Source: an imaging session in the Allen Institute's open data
# A small turn of the eye hands a picture to different cells in mouse visual cortex

A mouse stands still while one photograph flashes again and again. A neuron in its primary visual cortex answers every flash. Then the eye jumps sideways by about 7°. The neuron falls silent, and a neighbour 120 µm away, quiet until now, answers the next four flashes. The eye jumps back and the two cells trade places again. The picture on the screen has stayed the same throughout.

This is an especially clear case of something that happened throughout the session described here. Many of the excitatory cells look erratic, responding vigorously to a picture at one moment and ignoring it minutes later. Part of that variability, and in a few cells about half of it, followed from where the eye was pointing. Eye position predicted responses better than running, pupil size or elapsed time, and a shift of a few degrees altered the population's code for a picture more than half an hour of viewing did.

## The circuit and the experiment

The 62 cells, a few of which may be dendrites, lay 175 µm deep in layer 2/3 of primary visual cortex, in a patch about 400 by 350 µm. Excitatory neurons in this layer combine input from layer 4 with input from their neighbours and send the result to higher visual areas. Each has a receptive field, a region of the retina within which a particular pattern excites it. Here the excitatory cells made the calcium indicator GCaMP6f, so firing showed as brightening under a two-photon microscope. The neuropil, the mesh of labelled axons and dendrites between the cell bodies, gave a pooled signal from many more excitatory neurons.

The animal was a 97-day-old female, head-fixed on a running disc. She had been trained to lick when a repeating picture changed. On this day the spout was withdrawn and she only watched. The eight photographs were not her training set, and she had seen them in just one earlier session. A picture appeared for 250 ms every 750 ms for an hour, with 356 changes of picture and 203 flashes left out. Five minutes of grey screen came before and after, and a short film closed the session.

Two cautions apply. Angles come from the eye camera and an assumed eye size, so their scale is approximate. Also, some screen light leaked into the microscope. The leak confirmed the stimulus timing, but together with neuropil it made nearly every cell look responsive. The cell responses below have both removed.

## Most cells answer one or two pictures, or none

Thirty-seven of the 62 cells (60%) responded consistently to at least one picture. Twenty of these responded to only one, and most of the rest to two or three. A typical cell's second-best picture drew 30% of its best response on independent trials. Clear responses reached half their height about 150 ms after the flash began. They were very unequal in size: one cell supplied about a quarter of the summed response.

Cells that ignored the pictures were not necessarily unresponsive. Three of the four cells most strongly driven by the film had little or no response to any photograph. Such sparseness is well known in this layer. It probably reflects selective input combined with inhibition that keeps most cells below threshold.

## Many cells respond mainly within a window of gaze

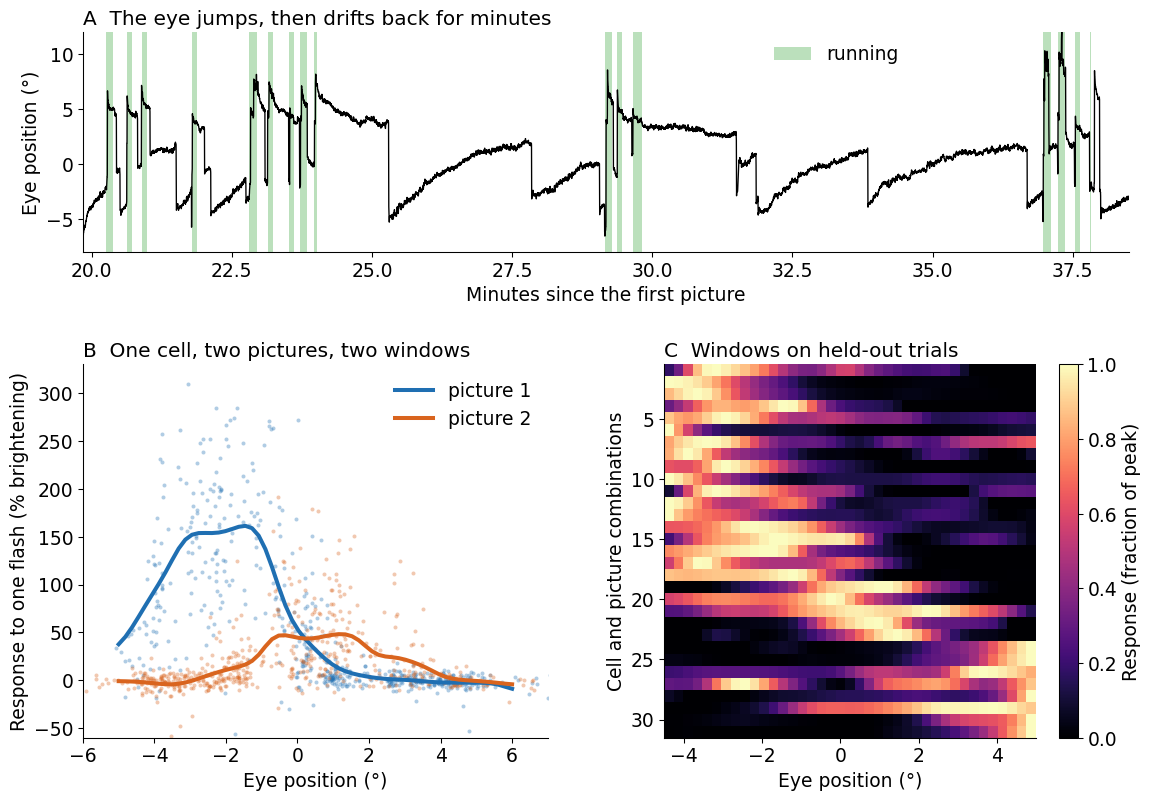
The eye made 170 saccades, or rapid jumps, during the hour, with a median size of 5.4°. Between them it slid back towards a resting position with a time constant of roughly a minute (panel A). It spent 90% of the time within a horizontal span of 9° and a vertical span of 2.4°. The jumps and slow returns thus swept each picture back and forth across the receptive fields.

In 23 of the 37 responsive cells, the response to the best picture depended on horizontal eye position. Chance would have produced fewer than one such cell. The eye's typical position also shifted by about 3° over the hour, but nearly as many cells depended on gaze once slow trends were allowed for. The most active cell shows how complete the dependence could be (panel B). It responded to 104 of 106 flashes of its best picture when the eye lay within one 2° band. With the eye 3° or more to one side of that band, it responded to only a handful of 220. A cell that seems unreliable over the hour was almost perfectly reliable at the right gaze.

Different cells had different windows, and together they covered the range the eye visited (panel C). Half or more of the windows ran off the edge of that range and may be much wider than they appear. Those with both flanks roughly in view had a median width of 3.5° at half height. Across all 37 cells, the response in the least favourable third of eye positions was typically less than a fifth of that in the most favourable third. The windows persisted: their shapes in the first and second half-hours correlated at a median of 0.86.

The likely mechanism is ordinary receptive field geometry. When the eye turns, a different piece of the photograph falls on the cell's receptive field. Mouse receptive fields are usually described as 10° or more across, but a much smaller shift can move an edge from an exciting subregion to a suppressing one. The firing threshold, and an indicator that favours bursts, would narrow the window further.

An alternative is that a signal about eye position turns the cell's overall gain up and down. The example cell argues against this, because its window for a second picture lay about 3° from the first. Its preferred picture therefore reversed with gaze, which a simple change of gain cannot produce. Only five cells had windows for more than one picture, however, and in one of them the windows coincided. Receptive fields were not mapped, so the geometric account remains an inference.

## A saccade switches cells by the next flash

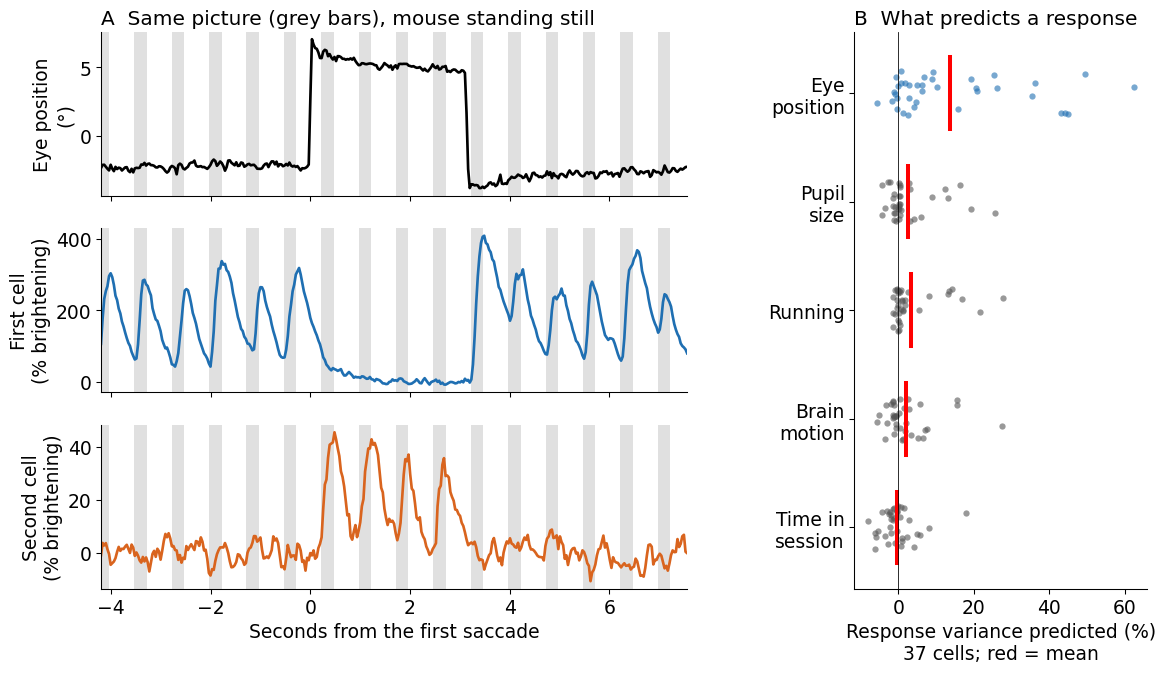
Panel A shows the exchange described at the start. While the picture stayed the same, about a third of saccades silenced one recorded cell and recruited another. With the eye steady, only 3% of comparable pairs of flashes showed such a swap. When a saccade carried the eye into a cell's window, the median response rose from 5% of the window's peak to 81% on the next full flash. When it carried the eye out, the response fell from 93% to about zero. The change went in the expected direction in 242 of 293 such cases. That speed fits a change in retinal input much better than a slow change in brain state.

Eye position predicted on average 14% of the flash-to-flash variance in a cell's response on held-out trials (panel B). The median was 6%, but nine cells exceeded 25% and the highest reached 62%. Running predicted 3.4% on average, pupil size 2.5%, movement of the brain 1.9% and time in the session almost nothing. When the mouse stood still, eye position still predicted 11% and pupil size almost nothing. Nor were cells simply slipping out of focus as the eye moved, since their resting brightness typically differed by less than 1% across the range of gaze.

Saccades are known to send a non-visual signal to this cortex through the pulvinar nucleus of the thalamus (Miura and Scanziani, 2022, Nature). Here the neuropil brightened by about 3% after saccades on the grey screen, which could reflect that signal or the screen's edges crossing the retina. But a brief signal cannot account for the windows, which were still present more than ten seconds after the last saccade, while the eye was only drifting.

Gaze did not govern every cell. The second most strongly driven cell responded about equally at all eye positions, and most of the variance in most cells remained unexplained. The tolerant cell may pool inputs from several positions, or it may have faced a uniform part of its picture. Other work finds that receptive fields in this layer can combine a part that tolerates shifts with a part that does not (Ding and colleagues, 2026, Nature Neuroscience).

## The population code changes more with gaze than with time

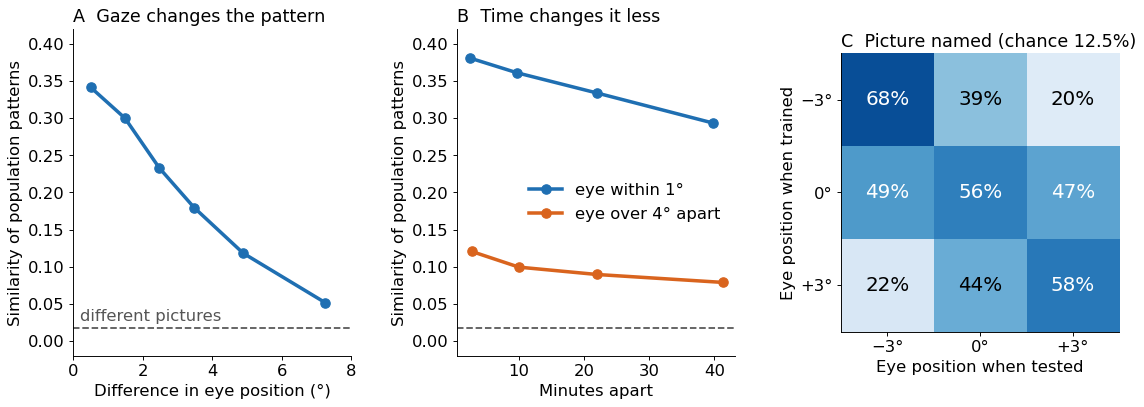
In the stationary mouse, two showings of the same picture, each averaged over a run of flashes, evoked population patterns that correlated at 0.34 when the eye positions were within 1°. The correlation halved at 3 to 4° and fell to 0.05 beyond 6° (panel A). Entirely different pictures gave 0.02. For these cells, a picture displaced by 6° or more was nearly a different picture.

Time had a smaller effect (panel B). With gaze matched, similarity declined from 0.38 for showings less than five minutes apart to 0.29 for showings 30 to 60 minutes apart. That loss is about what 2° of eye movement cost. Behavioural state is known to contribute to the apparent drift of visual codes (Sadeh and Clopath, 2022, eLife), and this session suggests that eye position can contribute too.

A downstream neuron whose weights suited just one gaze would feel the difference. A linear readout of the 62 cells named the picture on 60% of single flashes at the eye position where it was trained, against a chance level of 12.5%. About 6° away it scored 21% (panel C). A readout trained across all positions reached 56%, so the identity of the picture was not lost. It had moved to other cells. The neuropil's response changed little across three ranges of gaze, at 3.6%, 2.9% and 3.1%, as expected if cells were taking over from one another. Tolerance to eye movement can probably be built by pooling many such cells.

## Running boosts responses and also moves the eye

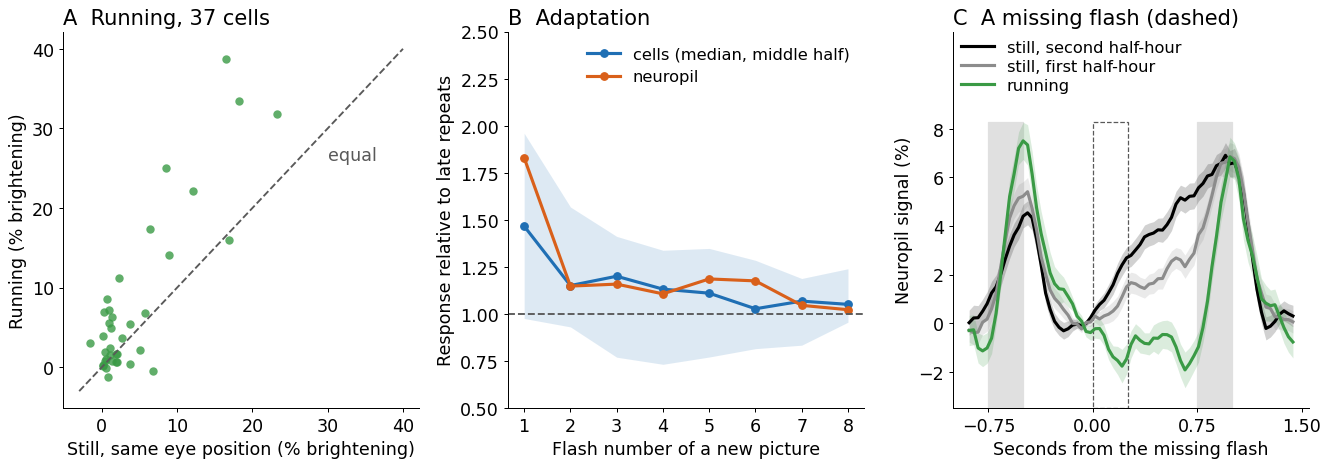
The mouse ran during 11% of flashes. While she ran, her eye sat about 5° to one side of its usual stationary position. Running therefore changed both the state of the cortex and the image on the retina.

Taken at face value, running had mixed effects. It more than doubled the responses of 11 cells and cut those of a dozen or so others to less than half. About two-thirds of the apparently suppressed cells were also cut to less than half when the stationary mouse held her eye in the running position. Most of the apparent suppression could thus be explained by cells losing their part of the picture.

With horizontal gaze matched, the mean response was 1.9 times larger during running and the arousal that came with it (panel A). The boost came mainly from the strongly driven cells, and about a third of the 37 did not increase at all. The neuropil response rose by a similar factor of 1.8. Enhancement by running is well established (for example Pakan and colleagues, 2016, eLife) and is usually attributed to neuromodulation and altered inhibition. This session shows how an eye movement can make an enhancing state look suppressive in a particular cell.

## Most adaptation is over after one flash

The first flash of a new picture drove the neuropil 1.8 times as strongly as late repeats did. By the second flash the ratio was below 1.2 (panel B). The responsive cells followed a similar course. Their first response was a median of about 1.5 times the late one, not reliably less than in the neuropil, and 25 of the 37 showed some decline. Cells differed widely: about a quarter had a first response at least twice the late one, while the most active cell did not adapt at all.

Short-term depression at synapses is a plausible cause of this fast decline, and it has been proposed as the memory that lets mice detect changes in this task (Hu and colleagues, 2021, PLoS Computational Biology).

Responses also weakened modestly over the hour. In the stationary mouse with gaze matched, the neuropil's flash response fell by about 15% between the first and last quarter-hours. The median cell's fell by about a fifth, a change at the margin of statistical reliability, although one strongly driven cell nearly tripled its response. The tissue crept about 12 µm sideways during the hour, so a slow change of focus cannot be separated from habituation.

## A missing flash releases a ramp, but only at rest

When a flash was left out, only two of the 62 cells increased their activity, and only one did so convincingly. The neuropil, however, climbed steadily through the gap (panel C). In the stationary mouse it rose by 3.9%, about 70% of the peak response to a real flash. The ramp doubled as the session went on, from 2.6% in the first half-hour to 5.3% in the second. During running there was no ramp, and the signal fell by 1.4% over 24 omissions. Even at rest, the ramp was smaller when the pupil was larger. Because it starts just as a flash is due, it may also supply part of the neuropil's apparent flash response at rest.

Inhibitory VIP neurons are known to ramp during omissions of familiar pictures, and much less with novel ones (Garrett and colleagues, 2020, eLife). Those neurons were not labelled here, so this ramp should come from excitatory tissue. It need not signal a violated expectation. Between flashes the neuropil sat about 2% below its level on a prolonged grey screen. In the first ten minutes the ramp merely carried it back to that level, but in the last ten it overshot by 3 to 4%. After the final flash of the hour, the neuropil stayed raised for about eight seconds. The one convincing omission cell was also the second most active cell on the grey screen.

One reading is that each flash suppresses ongoing activity, which recovers when the next flash fails to arrive and, after long exposure, rebounds. That is a guess, and a growing expectation of the flash could also produce a growing ramp.

## Activity on a blank screen says little about the picture code

With nothing to see, the median cell produced 0.3 large calcium transients per minute, compared with 1.0 during the pictures. Nineteen cells produced none in ten minutes, and two cells produced almost half of the total. A cell's rate on the grey screen did not predict its rate during the pictures (rank correlation −0.04).

Pairs of cells were nearly independent on the grey screen. Their mean correlation was 0.02 or less once the activity they shared with the neuropil was removed, and about 0.05 with most of it left in. Preferring the same picture or lying close together added at most 0.02, and even that depended on how neuropil was removed. Picture preferences were weakly alike only among the closest neighbours.

During the pictures, gaze created much stronger coupling. Cells that shared a picture and had overlapping windows fluctuated together from flash to flash, with a correlation of 0.14. Those with opposed windows fluctuated in opposition, at −0.11. With eye position accounted for, these values became 0.05 and 0.02, and on the grey screen both kinds of pair were almost uncorrelated. What looks like mutual excitation or competition between these cells was largely a shared dependence on one moving eye.

## How far this reaches

These results come from one small patch of cortex in one mouse. Head-fixed mice make saccades when they attempt to turn their heads, and another study measured these at about 12° (Meyer, O'Keefe and Poort, 2020, Current Biology). The saccades here were less than half that size, so either this mouse made small ones or all the angles above are underestimates. The comparisons between gaze, arousal and time do not depend on that scale.

One session cannot show whether passive viewing or the relative newness of the pictures made gaze unusually important. It does show that some of these cells were far more dependable than their average behaviour suggests, and that repeating a picture on the screen did not always repeat it for the cortex.

